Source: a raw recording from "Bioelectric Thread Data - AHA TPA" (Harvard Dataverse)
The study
Bioelectric threads are fibrin threads seeded with human iPSC-derived cardiomyocytes (WTC-GCaMP6f line), meant to carry excitation between pieces of heart tissue. Here one isolated, perfused healthy rat heart received three sutures in turn.

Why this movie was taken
It is one of repeated trials, unpaced or paced, on that heart, made to test delivering the thread by suturing; trials are not independent samples. It shows the left ventricle with suture 2 stitched in; the trigger channel recorded no stimuli. Left: raw fluorescence (grey, gamma 0.7, inferred green camera). Right: dF/F, 0-21.8%, square-root scale, black-purple-orange-pale yellow, against a running 4 s resting baseline, lightly smoothed and damped in dim areas. The channel mixes GCaMP6f calcium (human cells only) with a weak di-4-ANEPPS voltage signal from the rat heart (1-2%, brightening on depolarisation). About 33 µm per pixel before 3x enlargement. Whole recording, 0-16.38 s: 546 frames of 30 ms, each averaged from 1 ms frames. Motion is not corrected, so flicker at edges and texture can be movement; glow beside tissue can be scattered light. Use of a contraction blocker is not recorded. No label marks the suture in the frames.

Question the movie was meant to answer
Without pacing, does fluorescence change in the suture or heart, where and when, and can it be told from movement?

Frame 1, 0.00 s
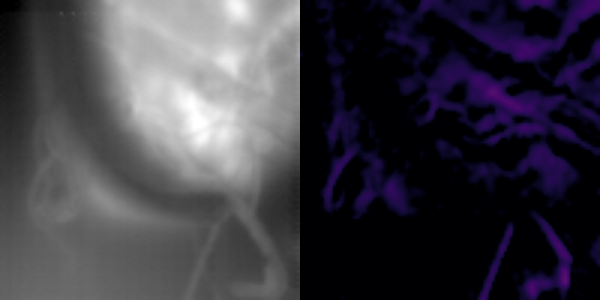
The rat left ventricle is perfused through its coronary arteries, so its muscle can stay alive and beat from its own pacemaker. In each cycle, sodium and then calcium currents depolarise the myocytes, gap junctions pass excitation between cells, and calcium release drives contraction. The suture adds human iPSC-derived cardiomyocytes on fibrin. These cells can also fire spontaneously, and only they carry GCaMP6f, which brightens when cytosolic calcium rises; the rat muscle contributes just a weak di-4-ANEPPS voltage signal. With no stimuli recorded, the trial asks whether the graft or heart is active by itself, and whether any such activity stands apart from movement. Even synchronous signals would not prove coupling, since the heart's pull moves the thread.

At this moment neither tissue shows a clear activation. The ventricle is bright at rest, which reflects dye, autofluorescence and illumination rather than excitation. Two strands leave its lower margin, one bending back at its end, and are probably free suture ends, though unlabelled. Fractional change is low and follows surface texture on the ventricle and the lengths of the strands, with similar faint signal around the loop beside the heart. That pattern fits small displacements or residual baseline differences at least as well as calcium or voltage; one frame cannot separate them.

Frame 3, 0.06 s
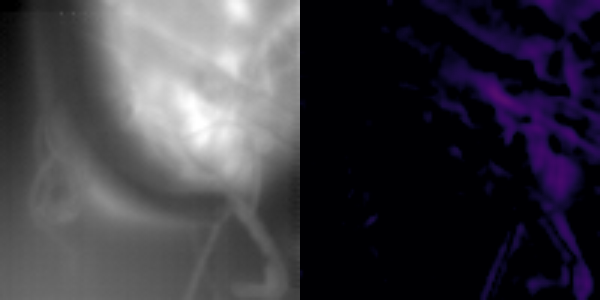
The heart is probably shifting mechanically and carrying the suture ends with it, rather than either tissue firing. On the strand that bends back, the fractional signal moves from its inner side to its outer side within 60 ms, and the straighter strand's single band breaks into thin parallel lines. A calcium rise in the human cardiomyocytes should brighten the cell-bearing thread along its body, not trade one edge for the other, so displacement explains this better.

The ventricle gains some signal near where the strands leave it, while the faint signal around the loop beside the heart fades. In healthy rat ventricle, excitation typically crosses the wall in tens of milliseconds or less, so a voltage signal should brighten broad areas of muscle almost together; this change stays patchy and texture-bound. Weak depolarisation hidden beneath the movement remains possible. Whether active contraction, relaxation or perfusion drives the shift cannot be told yet.

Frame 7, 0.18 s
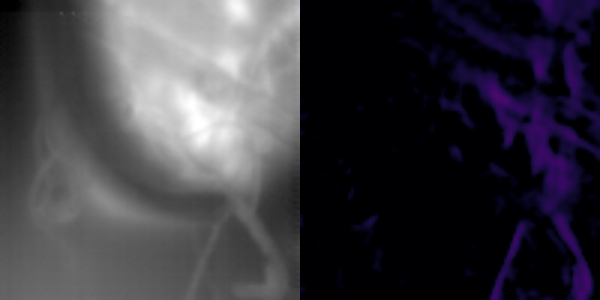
The heart and threads have mostly settled after the quick shift, and neither tissue shows a clear beat of its own. Within 30 ms, the straighter strand's paired lines merge back into one band, which then holds at about the same low level. The bent strand loses the signal along its hooked end but keeps it along its outer side. A GCaMP6f transient in human iPSC-derived cardiomyocytes typically rises over tens to hundreds of milliseconds and decays more slowly, so this abrupt re-forming followed by a plateau favours small displacement. A low, sustained calcium level cannot be excluded.

On the ventricle, signal remains tied to surface texture. A dark gap among the bands widens by 0.12 s and partly refills by 0.18 s, while the patch above the strands dims slightly. That modest reversal suggests the wall is probably relaxing or drifting back; repolarisation could also dim muscle, but no broad depolarisation preceded it.

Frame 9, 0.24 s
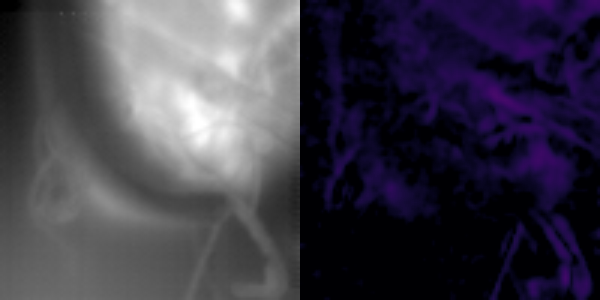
The rat ventricle may now be depolarising, the first change here broad enough to suggest a beat. Between 0.21 and 0.24 s, faint fractional signal spreads over much of the visible muscle, including areas that were blank, instead of staying on its surface texture. Near-simultaneous gain is what di-4-ANEPPS should report when sodium current and gap junctions carry excitation across the wall, too fast for 30 ms frames to show a direction.

Movement remains a strong rival. The bent strand begins to split into parallel lines by 0.21 s, before the broad gain, and the straighter one follows by 0.24 s, so the threads are displaced again without brightening along their bodies as a GCaMP6f rise should. Glow also appears beside the heart, probably as scattered light or a shifting edge. The bath around the strands stays dark, which argues against a uniform illumination change. Whether the muscle signal persists and then falls together will help separate an action potential from displacement.

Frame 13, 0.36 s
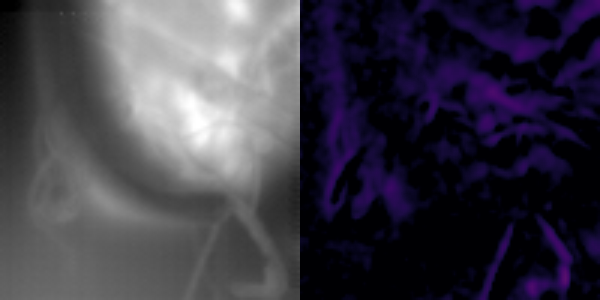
The rat ventricle has probably completed one brief spontaneous depolarisation and is now repolarised, with no stimulus recorded. The signal strengthens across most of the visible muscle at 0.27 s, drops sharply by 0.30 s, then retreats onto surface bands that barely change through 0.36 s. This rise and fall lasts under about 100 ms. Rat ventricular action potentials are typically this short because strong transient outward potassium current repolarises the cells early, and the low amplitude, about 1%, suits di-4-ANEPPS. The glow beside the heart swells with the muscle, fitting scattered light from it, but its outer edge lingers after the muscle has dimmed, so movement contributes there.

The threads behave differently. Their paired lines merge into single bands by 0.30 s and hold while the muscle dims. The bent strand's signal is back on its inner side and hooked end, as at 0.00 s, so the thread has swung back, opposite to its first shift. No slow GCaMP6f transient accompanies the ventricular event, so the human cells are not visibly activated. The bent thread moved before the broad gain, and wall displacement could add to it. Recurrence with the same shape would strengthen the case for a beat.

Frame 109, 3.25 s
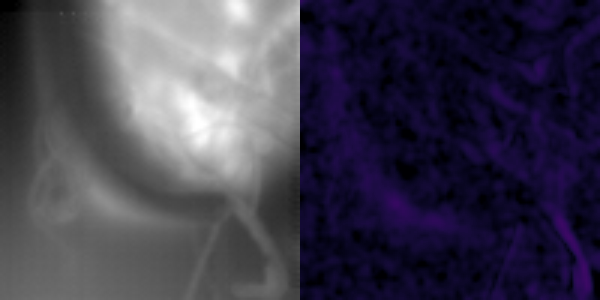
The rat ventricle is beating spontaneously and almost regularly: the brief depolarisation recurs eight times between 0.36 and 3.25 s, the first early, 0.27 s after the previous beat, and the rest 0.33-0.36 s apart. Most visible muscle gains about 1% together at each, as at 2.95 s, and loses much of it within 30 ms, as expected when gap junctions spread excitation rapidly and potassium current repolarises the cells early. At 3.25 s a faint diffuse gain marks the start of the next upstroke. Repetition with the same shape, including in smooth muscle away from the surface bands, makes movement alone an unlikely cause.

Muscle near where the strands leave stays raised until about 3.01 s and fades by 3.07 s. Local movement is the likeliest reason, with slower repolarisation possible; a human calcium transient would typically last longer.

The bent strand is already split into lines before the broad gain at 2.95 s and rejoins by 3.13 s, so it is being moved. The swing of heart and threads is strong until about 2.3 s and then weakens, although the depolarisations keep nearly the same size. No independent graft beat is evident.

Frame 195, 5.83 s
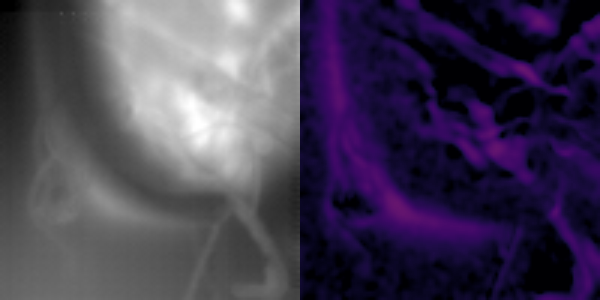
The rat ventricle keeps beating spontaneously, but its rhythm is broken once. After the beat at 4.96 s a full-sized depolarisation arrives only 0.18 s later, at 5.14 s, filling the upper muscle and the strands' exit region, and the next waits 0.45 s, until 5.59 s. That is a premature beat followed by a pause; since the pause does not fully make up the lost time, the early beat probably reset the pacemaker. An irritable ventricular site, perhaps stretched or injured by the stitch, or an early atrial or junctional beat could have fired it. The thread shows no calcium rise then, so the graft did not visibly trigger it.

The wall has meanwhile crept slowly out of place, so strong signal stays on its bands, the tissue edge and the neighbouring loop throughout the cycle. Sustained GCaMP6f calcium would be confined to human cells, so it cannot explain this pattern; changed filling, perfusion pressure or bath level could.

The bent strand thins by 5.53 s, before the gain at 5.59 s. Contraction cannot precede its own excitation, so atrial contraction, movement left from the previous beat or an outside push must contribute. No separate graft transient is evident.

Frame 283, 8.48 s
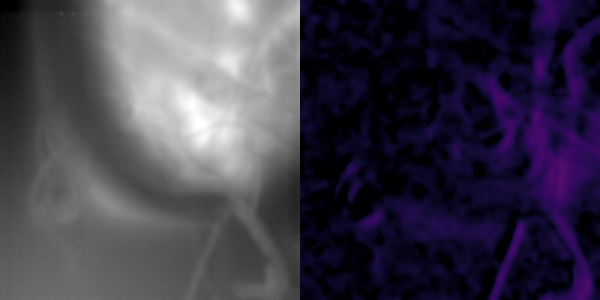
The rat ventricle goes on depolarising without stimulation, eight times since 5.83 s at 0.33-0.36 s intervals, while a separate movement of the wall runs beneath it. In the upper muscle each beat is a gain of about 1% that rises within a frame and is gone in under 100 ms, as di-4-ANEPPS should report. Muscle around the strands' exit behaves differently: it is raised at 8.17 s, already dark by 8.24 s, before the broad gain at 8.30-8.33 s, and restored by 8.42 s. Since that dimming leads the depolarisation, it is better explained by the wall moving or tilting than by voltage, and it masks the voltage gain there for a frame. Such a rapid fall is also unlikely for GCaMP6f in human cardiomyocytes. Both strands split and rejoin with the cycle, again as if pulled.

The displaced wall position of 5.83 s ended abruptly: between about 6.3 and 6.8 s the heart shifted back by some 10-15 µm, much faster than it had crept out. Release of fluid, pressure or tension fits a sudden return better than coronary tone relaxing; the running baseline is not the cause, because the tissue itself moved. No independent graft beat is evident.

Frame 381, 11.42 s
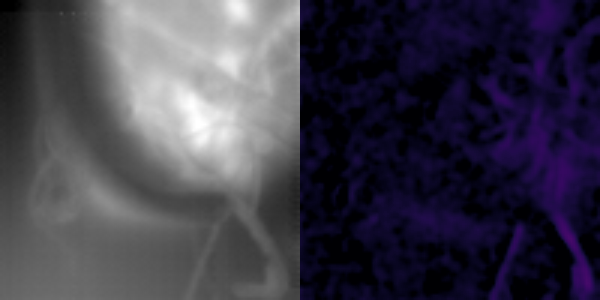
The rat ventricle is still depolarising spontaneously, nine times since 8.48 s with no pause, and voltage and movement separate clearly in time. Broad gains fill most visible muscle, including the strands' exit region, at 11.06 and 11.36 s. The second appears within 30 ms and is almost gone by 11.42 s, as gap-junction spread followed by rapid potassium-driven repolarisation would predict.

Between these gains the pattern is different: narrow wall bands and the tissue edge brighten slowly to 11.24 s while the exit region goes dark, then fade by 11.33 s. By 11.42 s another texture returns, resembling 8.48 s but weaker. These textures mark two wall positions, but the timing does not show which is contraction. Around 8.3-10 s the swing is strong and the exit region is dark as each depolarisation arrives; at 11.36 s the swing is weak and the same region is raised. Ventricular contraction should follow its upstroke at a steady delay, so part of the movement probably has another source, such as filling, atrial contraction out of step, or perfusion.

The strands split into lines at 11.18 s and later rejoin, without a slow body-wide GCaMP6f transient, so no independent graft beat is evident.

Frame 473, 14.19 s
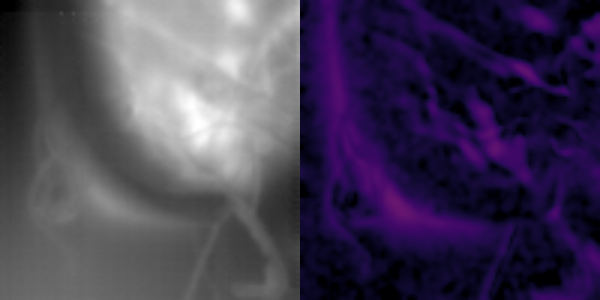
The human cardiomyocytes in the suture fire once, the only graft beat so far. From about 12.64 s the bent strand brightens along its whole body, starting where it leaves the heart. The rise reaches the hooked end about 60 ms later and, at 12.75-12.85 s, a segment inside the heart's margin, evidently the stitched part of the thread. The free thread peaks near 12.9 s, tens of per cent above rest, and lasts about 0.4 s at half height; the stitched segment peaks near 13.05 s. A sharp rise with slower decay along the cell-bearing body, many times larger than any swing, is what GCaMP6f calcium should look like. The spread, roughly 2 cm/s, suggests conduction from cell to cell, slower than the 9-11 cm/s of healthy human iPSC sheets [PMC7844414]. The straighter strand barely changes, so it carries few or no active cells.

The ventricle ignores the event: its depolarisations at 12.41, 12.74, 13.07 and 13.43 s keep their rhythm. The graft started about 0.23 s after one and 0.1 s before the next, and seven neighbouring ventricular beats brought no graft response, so neither tissue visibly drives the other.

By 14.19 s the calcium signal is nearly gone, and the wall has crept into a displaced position like that at 5.83 s.

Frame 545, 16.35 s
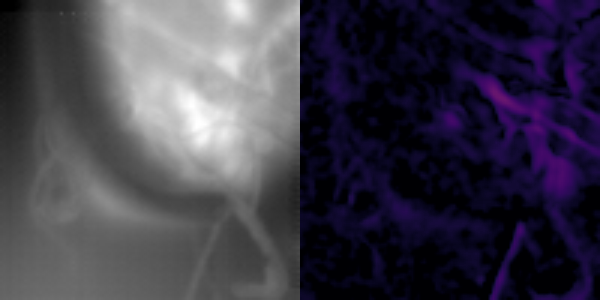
The rat ventricle ends the recording still beating spontaneously, six more times since 14.19 s at its usual 0.33-0.36 s spacing, while the human thread, after its single firing, stays silent. From 16.05 to 16.11 s the strands' exit region goes dark while the heart's edge gains signal, then at 16.14-16.17 s most visible muscle brightens, including many dark gaps. By 16.23 s that gain is gone and the exit region is raised, and it stays raised through 16.35 s. Taken alone, this order would make the later position contraction, since calcium release follows the upstroke. But at 11.36 s the depolarisation found the exit region already raised, so the order is not fixed and the wall's swing is only partly contraction.

The edge glow also starts before the gain, so scattered light alone, proposed at 0.36 s, is insufficient.

The persistent wall bands ended suddenly again: between about 14.4 and 14.9 s the heart shifted back, some 8 s after the previous return, which suggests a repeating outside cause, such as perfusate collecting and draining.

The strands split and re-form with the cycle without another GCaMP6f transient. A weak one could be hidden by movement. One thread firing set among regular ventricular beats gives no sign of coupling.

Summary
The rat ventricle runs on its own excitation: currents depolarise the myocytes, gap junctions spread excitation, and rapid potassium current ends each action potential. It depolarises 48 times in 16.4 s, about 178 a minute, each time as a gain of about 1% over most of the muscle that rises within a frame and is gone in under 100 ms. The rhythm is broken by a premature beat at 5.14 s, 0.18 s after the one before, and one slightly early beat at 0.54 s.

The human cardiomyocytes are a separate excitable tissue and fire once. From 12.64 s calcium rises in the bent strand where it leaves the heart, reaches the hooked end about 60 ms later, and also fills the stitched segment inside the heart's margin. The free thread peaks near 12.9 s, lasts about 0.4 s at half height and is almost back by 13.5 s. The straighter strand stays nearly unchanged.

The wall also moves. It swings with a period close to the beat, and it creeps out of place over several seconds and jumps back within about half a second, near 6.3-6.8 and 14.4-14.9 s.

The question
Yes, in both tissues. In the suture, the single event stands apart from movement because it is many times larger than the rocking, brightens the thread's whole body, spreads along it, and has the fast rise and slower decay of GCaMP6f. In the heart, the brief gain is probably voltage: it appears in smooth muscle at every beat with the same sign and size, while the swing changes strength and timing around it. Motion is still not excluded near edges, surface bands and the strands' exit, where line-splitting and dark gaps are mainly mechanical. Coupling was not seen: 48 ventricular beats accompany one graft event, and the ventricle's rhythm does not change when the graft fires. One graft event cannot rule coupling out.

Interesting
The graft fires once in 16 s. In unpaced recordings of the same suture it fired twice, 3.7 s apart, in one 16 s trial and not at all in another of 8 s, so it looks like a slow, irregular pacemaker. Human iPSC tissues freshly implanted in rabbit hearts also started out slow, about 0.34 Hz against 3 Hz for the heart, and were only intermittently entrained, without evidence of gap junctions [PMC12477673]. Stretch is a weak explanation here, as the firing did not coincide with either sudden wall shift. I am sure of the transient, unsure of its trigger. Longer recordings with an ECG, and pacing of the thread alone, would test this.

The sudden wall shifts come about 8 s apart, and slow creep with a sudden return at a similar spacing recurs in other trials of this heart. That regularity suggests fluid collecting and draining, or the perfusion system, more than coronary tone. The beat-rate swing does not keep a fixed delay from the depolarisation, so a pump, or atria beating out of step with the ventricle, may add to contraction. Pressure and atrial recordings would separate these.

The rate, near 178 a minute, is slow: untreated isolated rat hearts in one study averaged about 310 [PMC3953749]. Cooling, dye effects, or conduction block with a lower escape pacemaker could explain it. The rate is certain, the cause is not; atrial and ventricular electrograms plus bath temperature would distinguish these.

